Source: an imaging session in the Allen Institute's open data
# Deep visual cortex in a running mouse: a sharp picture code that blurs when the animal stops

This mouse had nothing to gain from the screen. Its reward spout had been withdrawn, and eight photographs flashed past for an hour whatever it did. It ran through three quarters of that hour anyway, at about 40 cm/s, and took one long rest in the middle. The session therefore shows the same 207 excitatory neurons, deep in primary visual cortex, seeing the same pictures in two very different states.

During running, the cells' response to a single flash identified the picture 92% of the time. During stillness it did so 60% of the time, although the cells produced no fewer calcium transients, and in the long rest the tissue around them fell into bouts of a rhythm near 4 Hz. The circuit also responded weakly to a picture it had seen ten or twenty seconds earlier, and more strongly just after an eye movement. And what looked like a population response to a missing picture came mostly from two large, very active neurons.

## The circuit and the experiment

The cells lay 375 µm below the surface, in a patch about 350 by 400 µm. That depth is near the border between layer 4, which receives the main visual input from the thalamus, and layer 5, whose pyramidal cells send cortical output to the rest of the brain. Cell bodies grew from about 12 µm across on one side of the patch to 14 µm on the other. The plane may therefore slant from one layer into the next, though no marker confirms this.

The neurons made the calcium indicator GCaMP6f and were imaged 31 times a second. "Activity" below means the summed size of a cell's distinct calcium transients, which favour bursts and miss many single spikes. The neuropil, the mesh of axons and dendrites between the cell bodies, gives a pooled view of the surrounding excitatory network. The cells' continuous fluorescence picks up smaller signals than the transients do, along with some stray light from the neuropil.

The mouse, a seven-month-old male, was head-fixed on a running disc and had been trained to lick when a repeating picture changed. These eight pictures were not its training set, and it had met them in only four earlier sessions. Each flash lasted a quarter of a second and was followed by half a second of grey. The picture changed 355 times, typically after 12 flashes, and 184 flashes were left out. Five minutes of grey screen came before and after, and a short repeated film ended the session. Even unrewarded, the mouse reacted to changes: it slowed by about 4 cm/s after them, against 1 cm/s after repeats.

## Most cells have a favourite picture and rarely burst for it

The basic responses were the usual ones for this cortex. The neuropil began to brighten within 80 ms of a flash, and cell activity peaked at about 180 ms. Of the 207 cells, 142 (69%) were driven selectively by the pictures, and each picture was the favourite of 11 to 28 of them. In a typical driven cell the favourite accounted for 52% of the response to all eight, measured on flashes not used to choose it.

Yet that typical cell produced a clear transient on only 6% of its favourite's flashes. An average flash drew transients from just four cells, 2% of the population. These figures understate firing: about two thirds of driven cells still brightened more for their favourite on flashes with no clear transient. The cells probably often answer with a spike or two, and inhibition may be what keeps bursts rare.

## Running sharpens the code

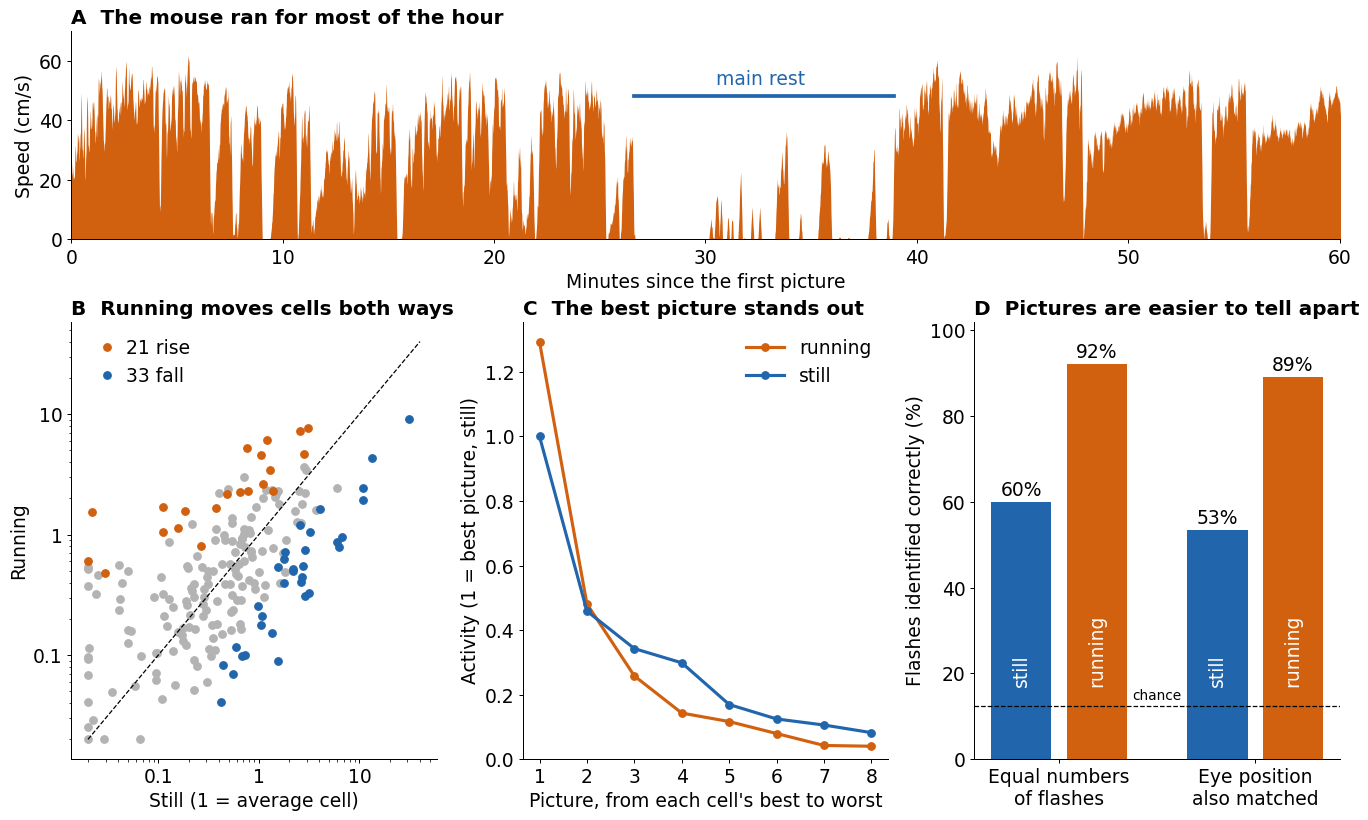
Running did not move the cells in one direction (panel B). It significantly raised the picture-time activity of 21 cells, typically about fourfold, and lowered that of 33, typically to a fifth. A cell's direction of change was moderately consistent between the main rest period and the remainder of the hour (correlation 0.35). Summed over all cells, activity during pictures was 22% lower in running, and activity in the grey gaps was 28% lower.

What improved was the contrast between a cell's favourite and the other pictures (panel C). Responses to the favourite rose by about 30%, while responses to the other seven fell by about 30%. The favourite thus stood about four times above the rest in stillness and eight times above it in running.

The population became much easier to read (panel D). A linear readout of the cells' fluorescence, tested on flashes it had not been trained on, named the picture on 92% of running flashes and 60% of still flashes; chance is 12.5%. The distinct transients alone gave 76% and 52%. The eye wandered more in stillness, but the gap remained when eye position was matched (89% against 53%). The eyelids also narrowed by about 10%, yet still flashes with the eye wide open scored no better. Nor did the gap come from slow drift in the recording. Short runs within the main rest scored 91%, and stops elsewhere in the hour scored 56%.

The fall in total activity is less secure than the sharpening. A flash drew transients from about as many cells in either state, and one very active cell accounted for over 40% of the fall. The flash-locked rise in continuous fluorescence was about 30% larger during running, and the neuropil's rise was about 40% larger. With eye position matched, the sharpening came from a doubled response to the favourite, with no fall in the others. A reading that fits these results is that running strengthens the input locked to the picture while removing large bursts in a minority of cells.

Other work agrees that coding can improve without more activity. Across mouse visual areas, running makes single cells more reliable even where it lowers their mean response (Christensen and Pillow, 2022). It also excites several classes of inhibitory neuron during visual stimulation (Pakan and colleagues, 2016). Stronger visual drive together with stronger inhibition could give the pattern seen here, but inhibitory cells were not recorded. The pupil was 22% narrower in stillness, so the cause could be arousal as much as movement itself.

## In the long rest the network falls into a 4 Hz rhythm

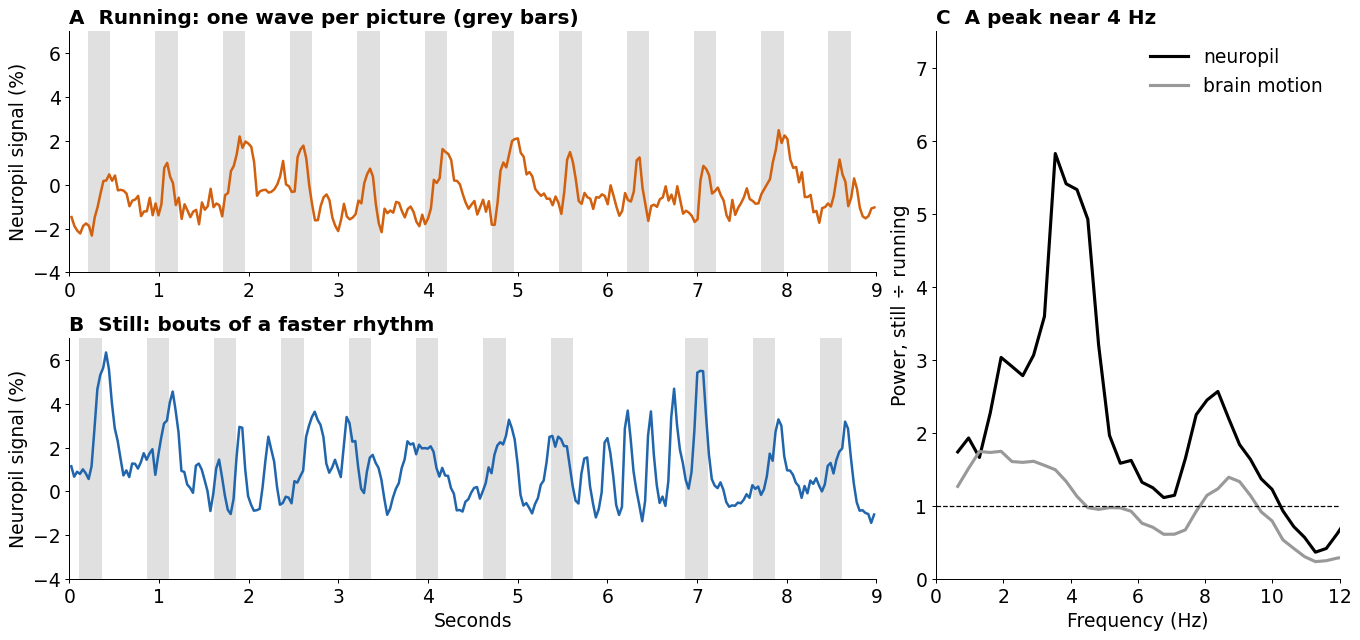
During running the neuropil followed the screen, with one wave per flash (panel A). During stillness it often broke into trains of waves about a quarter of a second apart. Panel B shows a strong example, in which one train carries on through a missing flash. Beyond the average response to the pictures, fluctuations at 3 to 5 Hz had 4.8 times more power in stillness than in running (panel C). They came in bouts: 36% of three-second stretches of stillness exceeded a level that running reached only 1% of the time.

The rhythm spanned the patch, with opposite edges rising and falling together (correlation 0.79). Sideways movement of the brain did not explain it, being only 1.2 to 1.3 times stronger in that band and almost uncorrelated with the waves. Any rhythm in the cell bodies could not be told apart from stray neuropil light, and their large transients had no distinct peak at that frequency. It may be mainly a rhythm of inputs and sparse single spikes.

The rhythm went with poorer coding. Among still flashes, the cells identified 66% of pictures when the rhythm had been weak in the preceding second or less, and 50% when it had been strong. It cannot be the whole explanation, however. Even 66% is far below the running figure, and stops outside the main rest had little rhythm but poor coding.

Recordings from inside single neurons have shown that visual stimuli can set off 3 to 5 Hz oscillations that reduce the responsiveness of mouse visual cortex (Einstein and colleagues, 2017). Such oscillations have been tied to the loop between thalamus and cortex (Nestvogel and McCormick, 2022). This is probably the same rhythm. If so, flashes meet the resting circuit at varying points in its cycle, and the response reflects that timing as well as the picture.

## The cells carry a trace of each picture for tens of seconds

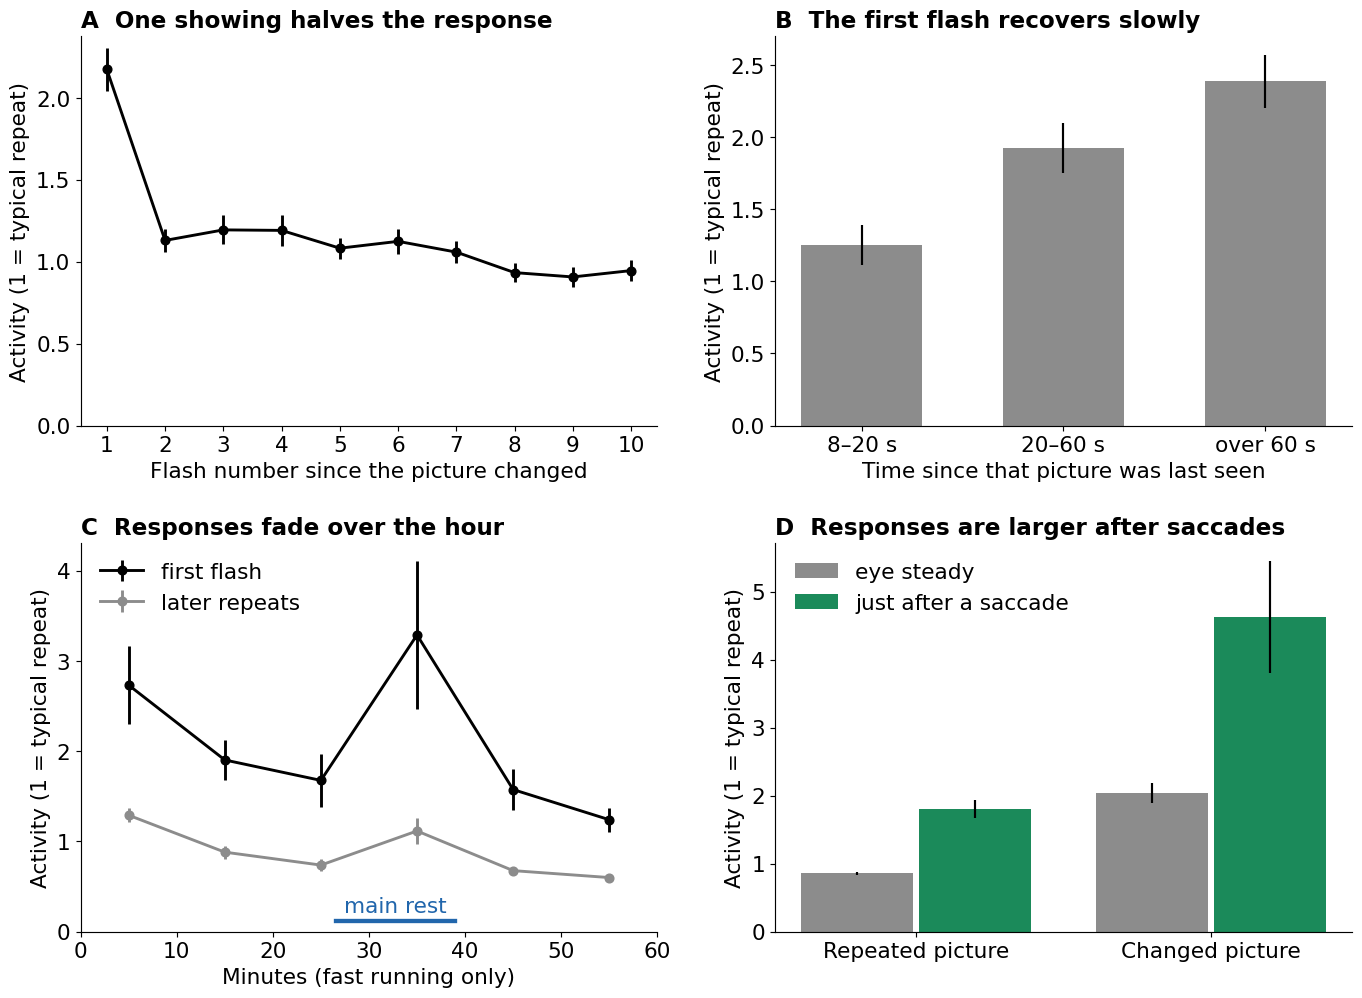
The first flash of a new picture evoked 2.1 times the activity of a typical later repeat (1.75 times in continuous fluorescence). Most of the drop was complete by the second flash (panel A), and 112 of the 142 driven cells showed it. The mouse's slowing did not produce it, since the ratio was still 1.9 on changes when the animal held its speed.

This much is standard. More telling is that changes were not all equal (panel B). When the incoming picture had last been seen 8 to 20 seconds earlier, with another picture shown in between, it evoked only 1.25 times the activity of a repeat. After 20 to 60 seconds away it evoked 1.9 times as much, and after more than a minute 2.4 times. The dependence on time away held after allowing for the incoming picture, the outgoing picture, running and time in the session. Most of the evidence comes from the weak response to quick returns; further growth beyond 20 seconds was uncertain. Later repeats were the same size however long the picture had been away.

A circuit that only compared each flash with the last would treat all these changes alike. These cells behave as though each picture wears down its own pathway, which then recovers slowly while other pathways are in use. Depression of the synapses carrying that picture is a plausible mechanism, and it could lie here or earlier in the visual pathway.

A slower decline ran through the whole hour (panel C). Comparing only fast running, activity in the last ten minutes was half that in the first ten, and 106 of the 142 driven cells declined. The indicator had not faded. The tissue was as bright at the end as at the start, activity on the grey screen was twice as high after the pictures as before, and the closing film evoked more than twice the activity of the last pictures. The patch drifted about 15 µm sideways, but cells that held their brightness declined just as much. The pupil widened over the hour, which argues against drowsiness. Habituation to these eight pictures is one candidate. The bump around the main rest comes from too little fast running to show that resting restores the response.

## Responses rise briefly after an eye movement

The mouse made about 480 rapid eye movements, or saccades, during the hour. A repeated picture arriving within half a second after one evoked 2.1 times the activity it did when the eye had been steady (panel D above; 225 such flashes). In continuous fluorescence the boost was smaller, about 1.3 times. Saccades tended to come as the mouse briefly slowed, and allowing for running, brain motion and time in the session reduced the boost in activity to about 1.7 times. They also came in clusters, and activity was often raised beforehand. Around isolated saccades, however, it stepped from 1.3 times the steady level just before to 2.3 times just after.

The simplest explanation is that a saccade moves the picture onto the receptive fields of cells that have not adapted to it. Two observations hint at something more. Changed pictures, to which the cells are less adapted, were also boosted about twofold, although only 26 changes followed a saccade. And saccades across a blank grey screen brightened the neuropil by about a third as much as a repeated picture did, with only a marginal rise in the cell bodies.

Mouse visual cortex is known to receive a non-visual signal about saccades from the pulvinar nucleus of the thalamus (Miura and Scanziani, 2022). That input, or a brief surge of arousal, may add to the effect of the shifted picture. The screen's edges also move on the retina during a saccade, so a purely visual cause is not excluded.

## Two large cells dominate the response to a missing picture

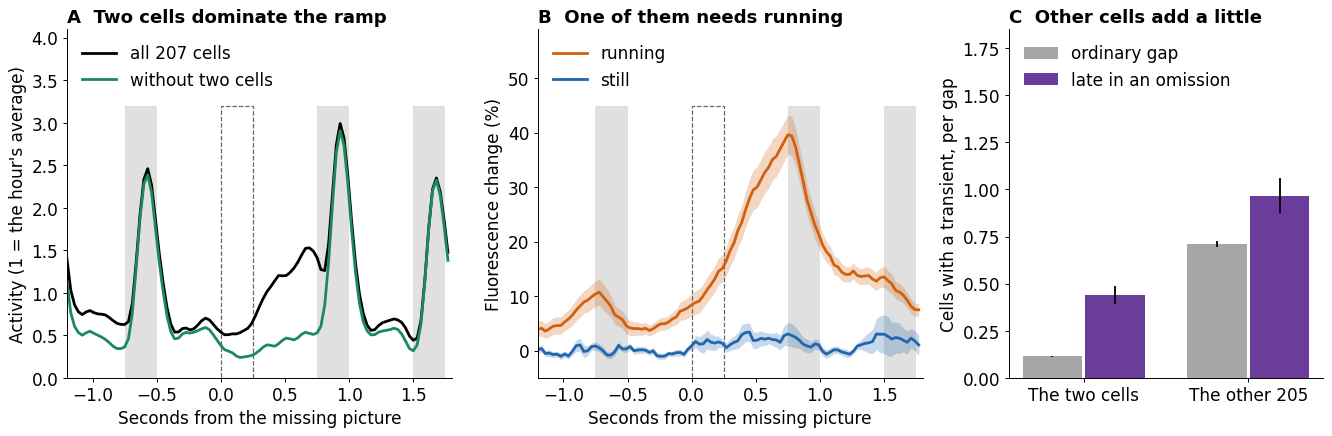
When a flash was left out, population activity climbed through the long gap, reaching 2.3 times its level in an ordinary gap (panel A). Two cells supplied 90% of that excess, and they led in both alternate halves of the omissions. They were also the two most active cells in the patch, producing 17% of all activity, so they weigh heavily in any sum. Counting transients regardless of size, they supplied just over half of the excess, and the other 205 cells fired about a third more often than in an ordinary gap (panel C).

One of the two was the most strongly suppressed cell in the patch (panel B). A picture cut its activity by 97% within about a tenth of a second. It then recovered during each grey gap, and when no picture arrived it simply kept climbing, starting before the missing flash was due. It fired late in 41% of omissions during running but in only 5% during stillness. The second cell began later, about 0.3 seconds after the flash was due, and over the hour it was three times more active in stillness than in running. The two were nearly independent from one omission to the next (correlation 0.12).

In all, eight cells were significantly more likely to fire late in an omission than in an ordinary gap. They were large, with a median diameter of 15.3 µm against 12.7 µm for the others. That hints at layer 5 pyramidal cells. The hint is weak, because large cells also yielded more detectable transients, and the size difference was not reliable among equally active cells.

Visible suppression was rare. Pictures raised activity above the preceding gap in 163 cells and lowered it in eight. Three of those eight were nearly silent on a steady grey screen and fired after particular pictures ended, so they are better seen as responding to a picture's disappearance. Calcium imaging cannot reveal suppression in a cell that is already silent, so the true number may be higher.

Electrical recordings in this task found that visual cortical firing ramps smoothly through omissions, with no break at the moment the picture is due (Nitzan and Buzsáki, 2025). VIP inhibitory neurons ramp in a similar way with familiar pictures, whereas such ramps are rare in upper-layer excitatory cells (Garrett and colleagues, 2020). The first cell here looks like an excitatory version, perhaps released from inhibition that each picture brings. Release alone is not quite enough, because during running both cells reached four to eight times their activity on a steady grey screen. A rebound after inhibition could explain that overshoot without any prediction of the missing picture.

## A few scattered cells act together

Once the average response to each picture was set aside, the cells varied almost independently. During running, the mean correlation between two cells' flash-to-flash fluctuations was 0.015, and the strongest shared pattern held about 3% of the variance. Stillness left the correlation about the same.

Shared preference mattered more than distance. Driven cells with the same favourite correlated at 0.033, against 0.013 for those with different favourites. Pairs 20 to 50 µm apart correlated at 0.019, and pairs over 200 µm apart at 0.013.

A few pairs were far more tightly linked. Among 377 well-sampled pairs with a common favourite, the top 5% in one half of the data correlated at 0.32 in the other half, against 0.05 for the whole set. Running, pupil size, eye position, adaptation, drift and the common neuropil signal explained part of this, leaving 0.20. These partners lay a median of about 225 µm apart, too far for light from one to contaminate the other. One trio, spaced 180 to 280 µm apart, rose and fell together across showings of its picture with correlations of 0.46 to 0.66, or 0.24 to 0.42 after the same allowances.

Similarly tuned cortical neurons are known to be preferentially connected and to share inputs. These small groups may be such subnetworks, although correlation cannot tell mutual excitation from a common source.

## How far this goes

All of this comes from one plane in one mouse, with 80% of the stillness falling in a single twelve-minute stretch. With no rewarded session or well-learned pictures for comparison, none of it can be attributed specifically to passive viewing or to the pictures' relative newness. The firmest results are the better coding during running, the rhythm during the long rest and the weak response to recently seen pictures. The omission cells and the tight groups were repeatable within the session, but they are too few to say how common such cells are at this depth.

